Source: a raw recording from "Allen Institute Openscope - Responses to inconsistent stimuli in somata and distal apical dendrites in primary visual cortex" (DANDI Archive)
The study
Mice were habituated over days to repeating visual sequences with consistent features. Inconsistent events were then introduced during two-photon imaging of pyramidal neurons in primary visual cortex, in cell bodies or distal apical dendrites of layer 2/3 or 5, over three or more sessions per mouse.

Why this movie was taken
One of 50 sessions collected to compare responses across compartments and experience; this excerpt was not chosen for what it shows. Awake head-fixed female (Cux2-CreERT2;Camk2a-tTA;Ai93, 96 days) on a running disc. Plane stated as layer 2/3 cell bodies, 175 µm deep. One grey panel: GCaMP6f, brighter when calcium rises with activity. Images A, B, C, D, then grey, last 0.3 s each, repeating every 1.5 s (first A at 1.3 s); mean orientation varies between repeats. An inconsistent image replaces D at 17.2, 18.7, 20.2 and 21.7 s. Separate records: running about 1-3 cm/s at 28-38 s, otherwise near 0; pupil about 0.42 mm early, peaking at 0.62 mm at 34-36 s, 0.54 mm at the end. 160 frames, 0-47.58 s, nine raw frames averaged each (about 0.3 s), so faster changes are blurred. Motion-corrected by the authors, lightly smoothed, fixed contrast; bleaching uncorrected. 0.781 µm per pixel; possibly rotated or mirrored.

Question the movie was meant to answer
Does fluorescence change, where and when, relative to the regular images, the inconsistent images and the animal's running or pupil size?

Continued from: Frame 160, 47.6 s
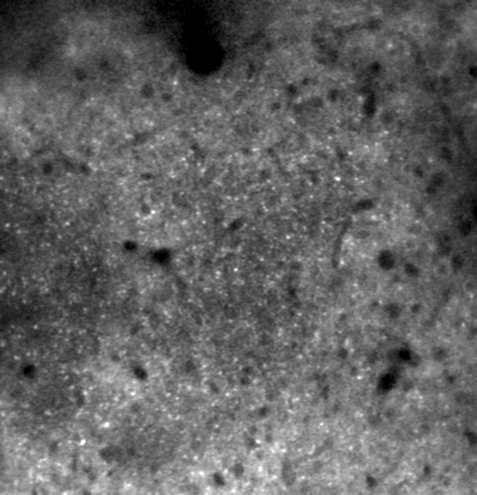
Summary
Layer 2/3 pyramidal neurons combine visual input from the thalamus with feedback from higher areas, while neuromodulators released with arousal adjust their gain. Spikes admit calcium, which brightens GCaMP6f. Here most signal comes from a puncta-rich neuropil with few recognisable somata.

From 0 to 17 s, with the mouse nearly still, the network showed no response to A-B-C-D or grey, only slow field-wide drifts of about 1%. It was unchanged by the four inconsistent images (17.2-21.7 s), and no rebound was visible. The field dimmed by about 1% at 26.6-27.5 s, as the pupil began to rise just before running. Running (28-38 s) and peak pupil (34-36 s) recruited no field-wide rise. Instead, neuropil around the large hollow dimmed by up to 4%, recovered as running ended, overshot by about 3% at 40 s and returned to rest by 42 s. The pupil fell to 0.44 mm at 42-44 s, then widened again to 0.54 mm.

At rest before running the tissue was stable, and vessel-like streaks kept their contrast throughout. During running it shifted by up to about 0.7 µm, fine puncta lost contrast together (31.1 and 35.3 s), and the plane did not fully return afterwards. Two dim spots, about 10 and 5 µm across, slowly filled in over roughly the first 30 s. Two small neuropil patches dimmed abruptly by 6-10% (30.2 and 41.9 s) and recovered within about 2-4 s.

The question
Partly. Fluorescence did change, but not with the images. Image-locked modulation of the field was below 0.1%, no more than for arbitrary periods, whereas an earlier session of this mouse with Gabor sequences showed about 2%. After inconsistent images the field changed by -0.07%, within the -0.22 to +0.08% spread after regular Ds, and no cell-sized site stood out. With only four events, small or sparse responses remain untested.

With running and pupil size there was a change: dimming near the hollow of up to 4%, plus movement-related loss of puncta contrast. Neither looks like calcium entry, and one running bout cannot separate running from arousal. The brief bright processes and rings near 35 s came with displacement, so they are not clear calcium events. Averaging, few visible somata and uncorrected bleaching limit all of this.

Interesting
First, this recording seems to report calcium poorly. In two earlier sessions of the same mouse at the same stated depth, about 200 places varied by more than 20% and somata flashed as rings. Here none did, and the single change above 10% was the slow filling of a dim spot. The persistent puncta and high even background could be autofluorescence, calcium-insensitive sensor or a plane that misses active cells. I am confident of the contrast between sessions, not of its cause. Imaging at a calcium-insensitive wavelength, spectral separation and a z-stack would distinguish these.

Second, the dimming around the hollow followed running and outlasted it with an overshoot. In other work, locomotion drives arterial dilation [PMC7556878], and more blood above the plane would absorb light. Tissue tilt could do the same, and no vessel profile in the plane widened. My confidence in the change is high and in the cause low. A plasma dye with a structural label would separate blood volume from movement.

Third, the slow filling of two dim spots while their neighbours stayed constant is unexplained. An unlabelled process leaving the plane is my guess, and a slow calcium rise in a dim cell is an alternative. Labelled microglia and a short z-stack repeated over minutes would test this. The two abrupt local dimmings are equally unidentified.

